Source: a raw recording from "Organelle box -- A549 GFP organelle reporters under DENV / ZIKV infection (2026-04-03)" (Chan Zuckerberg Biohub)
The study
Live A549 human lung adenocarcinoma cells, each well carrying one GFP-tagged organelle marker (LAMP1, NCLN, PNPLA2, RPL36, GOLGA2 or MAP1LC3B), were imaged in 3D every 6 h on a spinning-disk confocal. Wells were dengue-infected, Zika-infected or uninfected (two control wells).

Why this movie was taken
It is one of 9 fields of the dengue well C5 with the GOLGA2 marker; Zika (D5) and uninfected (A5, B5) fields share its layout and fixed contrast. Nobody chose it for what it shows. Left panel: GFP-tagged GOLGA2, a Golgi marker, as the archive's maximum projection, which may not span the whole cell depth; gamma 0.7, and the brightest parts can saturate. Right panel: label-free phase of the same field, one plane. Scale 0.352 µm per pixel. There are only 4 frames, at 0, 6, 12 and 18 h after the first; filming began a few hours after virus was added, exact delay and dose not given. No channel reports which cells are infected. Cells can move, divide or detach unseen between frames. Bleaching, drift and focus are uncorrected. Fields of one well may overlap and are not independent replicates.

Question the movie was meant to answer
Do the arrangement and brightness of the Golgi marker, and the look of the cells in phase, change over 18 h in the dengue well, and how does this compare with the Zika and uninfected wells?

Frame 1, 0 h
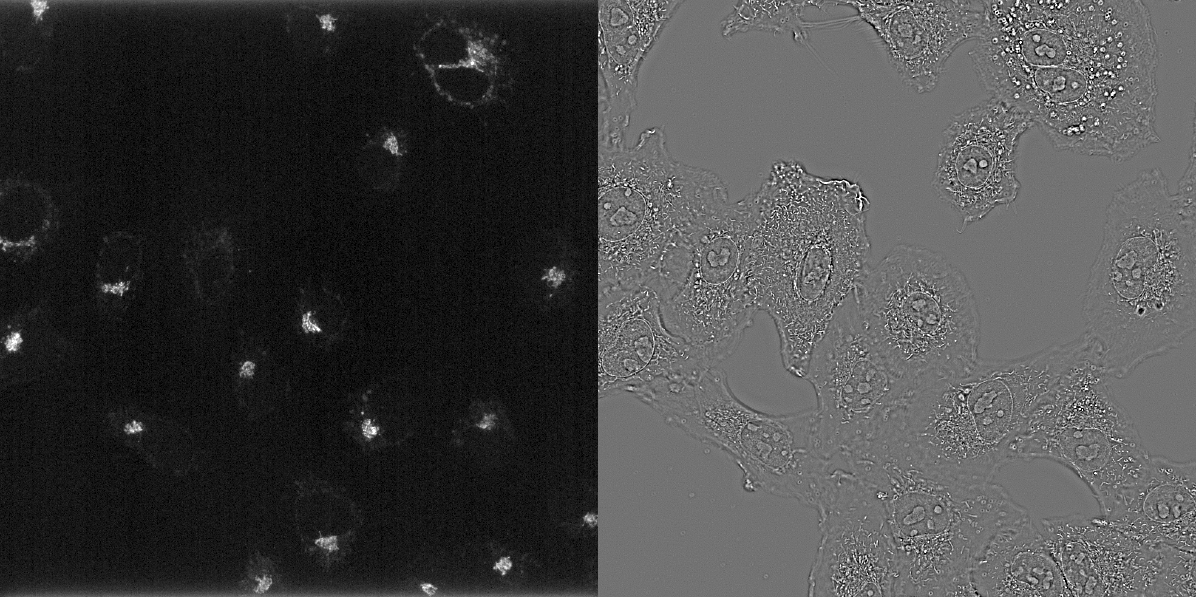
These A549 cells carry GFP-tagged GOLGA2 (GM130), a matrix protein on the cis face of the Golgi that helps tether incoming vesicles and link stacks into a ribbon. In interphase, dynein gathers those stacks along microtubules near the centrosome, so a compact cluster beside the nucleus indicates an intact ribbon. Dengue depends on this pathway: from other work, it replicates on remodelled ER membranes, buds into the ER, and matures in the Golgi and trans-Golgi network, where furin cleaves prM. The experiment asks whether infection alters Golgi arrangement or GOLGA2 level.

At this first time point most cells hold one dense cluster against one side of the nucleus, the normal interphase layout. The exceptions already vary: a large binucleate cell packed with phase-bright droplets or vacuoles wraps its Golgi around and between both nuclei, a cell at the left margin stretches its Golgi along the nuclear rim, and a cell with a ruffled edge shows only dim, scattered signal. Such differences probably reflect ploidy, cell state or expression level, and cannot be assigned to virus. In phase, the cells are flat, spread and subconfluent, with clear nucleoli and no widespread rounding, so there is no overt cytopathic effect yet.

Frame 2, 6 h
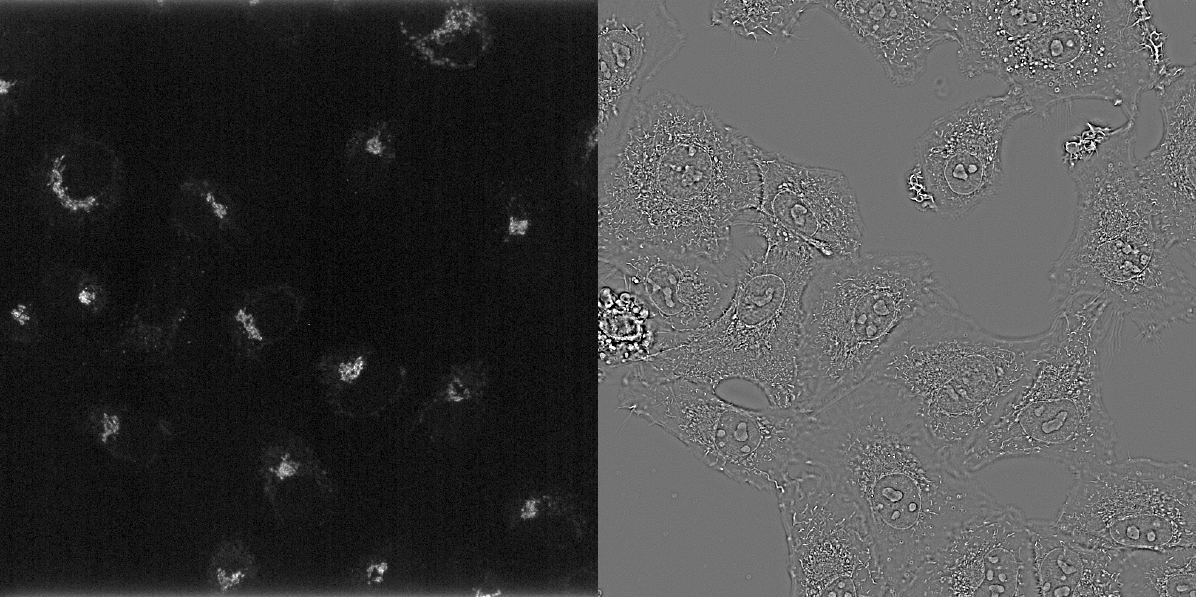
The Golgi ribbon stays beside the nucleus in nearly every cell but is beginning to loosen. Many GOLGA2 clusters are longer and more open, with a visible network inside: the typical cluster fills about 76% of its outline, against 86% at 0 h. Dimming alone would not open a ribbon, and clusters in two uninfected fields change little over the same interval. An early virus effect is therefore possible, but motile cells also remodel their ribbons, and the difference across this single field is still marginal.

The unusual layouts seem to be properties of particular cells. A large cell near the left margin, probably the one noted earlier, still drapes its Golgi around the nuclear rim as a thicker crescent. The binucleate cell keeps its droplets and its Golgi around both nuclei, and a cell resembling the earlier ruffled one, now deeper in the group, still shows only faint puncta. That argues against these layouts being newly triggered.

A rounded, blebbing body, probably a dying cell, has appeared at the left margin with a small Golgi cluster at its position. Whether it was one of the cells seen there before or came from outside the field is unclear, and one such cell cannot be pinned on dengue. Its neighbours remain spread and motile, with clear nucleoli, so there is no widespread cytopathic effect.

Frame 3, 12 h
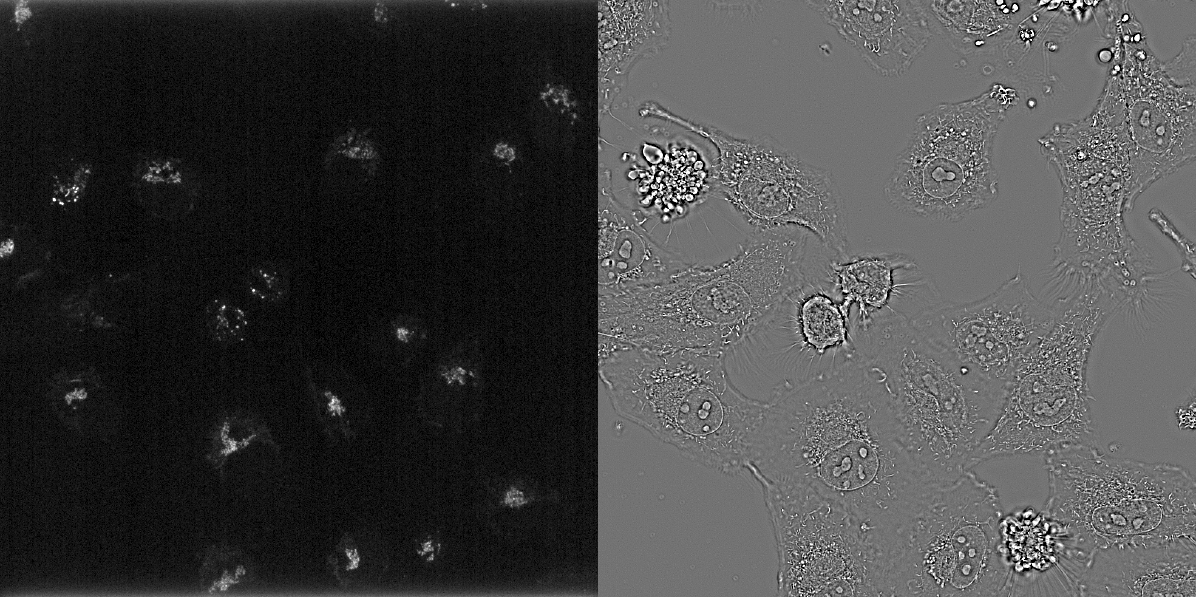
One cell has probably divided: near where a cell with a compact ribbon sat in the middle of the group, two small, partly rounded cells lie side by side, anchored by retraction fibres. Each has GOLGA2 in scattered puncta, as expected if the Golgi, broken up for mitosis, has not yet rebuilt its ribbon. In other mammalian cells, CDK1 phosphorylates GM130, which strengthens importin-α binding and so displaces the tether p115 (PMC6754406). This scatter need not involve dengue.

Cell death is spreading. The droplet-filled binucleate cell is gone from its place, leaving retraction fibres, phase-bright fragments and a blebbing mass at the field edge with a few bright GOLGA2 lumps, so it probably died. Another blebbing body, with bright separate Golgi blobs, lies where the crescent-Golgi cell was. It could be that cell, or the body seen at 6 h after drifting; the adjacent spread cell, with a similarly large nucleus and granular nucleolus, may be the crescent cell displaced. A third body, lower down, overlies a still clustered Golgi. Caspases cut Golgi tethers in apoptosis, which could explain the fragments, but nothing here reports caspase activity.

Most spread cells keep a juxtanuclear ribbon, now clearly looser than at 0 h, a shift absent from two uninfected fields. That fits an infection effect without proving one.

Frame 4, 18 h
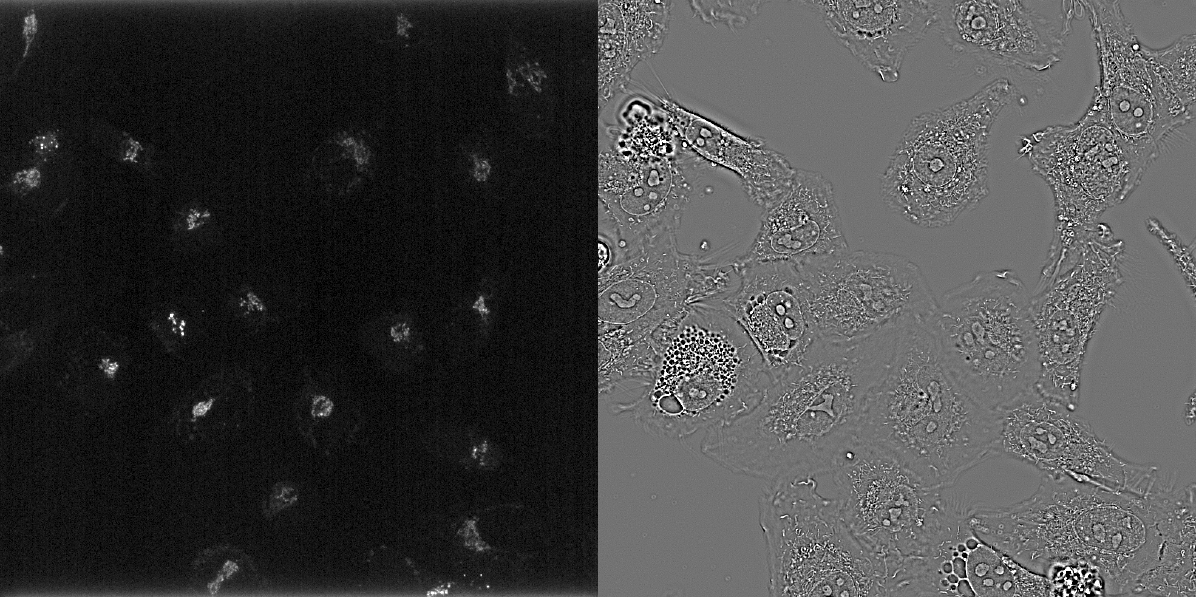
The new change is vacuolation. One cell's cytoplasm is packed with round vacuoles, mostly 1 to 2 µm across, yet its GOLGA2 remains compact. A smaller neighbour has fewer vacuoles and several bright, separate Golgi clumps, and a third vacuolated cell lies at the lower edge. Their lumens are phase-dark, unlike the phase-bright droplets of the binucleate cell at 0 h, so they are probably fluid-filled compartments and not lipid droplets: swollen endolysosomes, macropinosomes or dilated ER. In Zika-infected cells, ER-derived vacuoles of this kind precede paraptosis-like death (PMC6971992). A second field of this dengue well also has vacuolated cells now, and two uninfected fields have none like them, so a viral contribution is plausible, though no channel shows that these cells are infected.

The two small cells with scattered puncta are no longer there. Of the nearest cells, one is flat with a loose juxtanuclear cluster, as expected once a daughter has respread and dynein has regathered its stacks. The other is the small vacuolated cell with separate clumps. Neither was tracked, so Golgi reassembly is likely for at most one of them.

Blebbing bodies persist, the upper and lower ones both with punctate GOLGA2. Most cells remain spread, with a Golgi that is looser than at 0 h but still beside the nucleus; dengue has caused no field-wide dispersal by this time.

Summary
GOLGA2 marks the cis-Golgi, whose stacks are normally joined into a ribbon and held near the centrosome by dynein and microtubules. At 0 h most of these A549 cells carry one compact cluster beside the nucleus; a large droplet-filled binucleate cell and a cell at the left margin instead wrap it around the nuclear rim. From 6 h clusters become more open while staying juxtanuclear, and a first blebbing, probably dying body appears. By 12 h two small cells, probably daughters, hold scattered GOLGA2 puncta, as expected just after mitosis. The binucleate cell has been replaced by fragments and a blebbing mass at the field edge, and two other blebbing bodies are present. By 18 h three cells contain phase-dark vacuoles and blebbing bodies persist, but most cells remain spread with a loosened, clustered Golgi. The daughters were not tracked, so their ribbon repair is only probable.

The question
Yes for arrangement, with limits. Clusters loosen in this field: the typical cluster fills 86% of its outline at 0 h and 67% at 18 h (69% without dying or probable daughter cells). A second field of the dengue well falls from 83% to 61%, while two uninfected fields, one per control well, stay at 88% and 86%. Two Zika fields differ: one falls from 84% to 67%, the denser one changes little (82% to 79%). From other work, dengue and Zika disperse GM130 in Vero and BHK-21 cells at 48 h (PMC8648732), so a mild early form is plausible. Brightness does not separate the wells: signal per cluster falls about 40% here and in the second dengue field, 37 to 52% in Zika, and 47% and 9% in the uninfected fields, so bleaching or focus may account for it. In phase, blebbing bodies and dark vacuoles occur in dengue and Zika fields and were not evident in the uninfected ones at 18 h. There is one dengue and one Zika well, and infected cells are not identified, so well effects remain possible.

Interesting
1. Vacuolation does not go with one Golgi state. At 18 h the most vacuolated cell keeps a compact Golgi, while its smaller neighbour has separate bright clumps. That neighbour lies near the 12 h division site, so it could be a daughter with incomplete reassembly. The difference is clear; its cause is not. The NCLN (ER) and LAMP1 wells of this study, with dengue NS3 or dsRNA staining and imaging every 10 min, would separate dilated ER, endolysosomes, infection and lineage.

2. The droplet-filled binucleate cell probably died between 6 and 12 h, leaving bright Golgi lumps in a blebbing mass. Polyploid or stressed cells may be more vulnerable, but this is one cell; the crescent-Golgi cell's fate is unresolved. Nuclear and caspase-3/7 reporters, across infected and control wells, would test whether Golgi shape or ploidy predicts death.

3. One cell at 18 h has a ring-shaped GOLGA2 cluster. The ribbon may encircle the centrosome, or a projection may mimic a ring. Confidence is low; 3D imaging with pericentrin would show which.

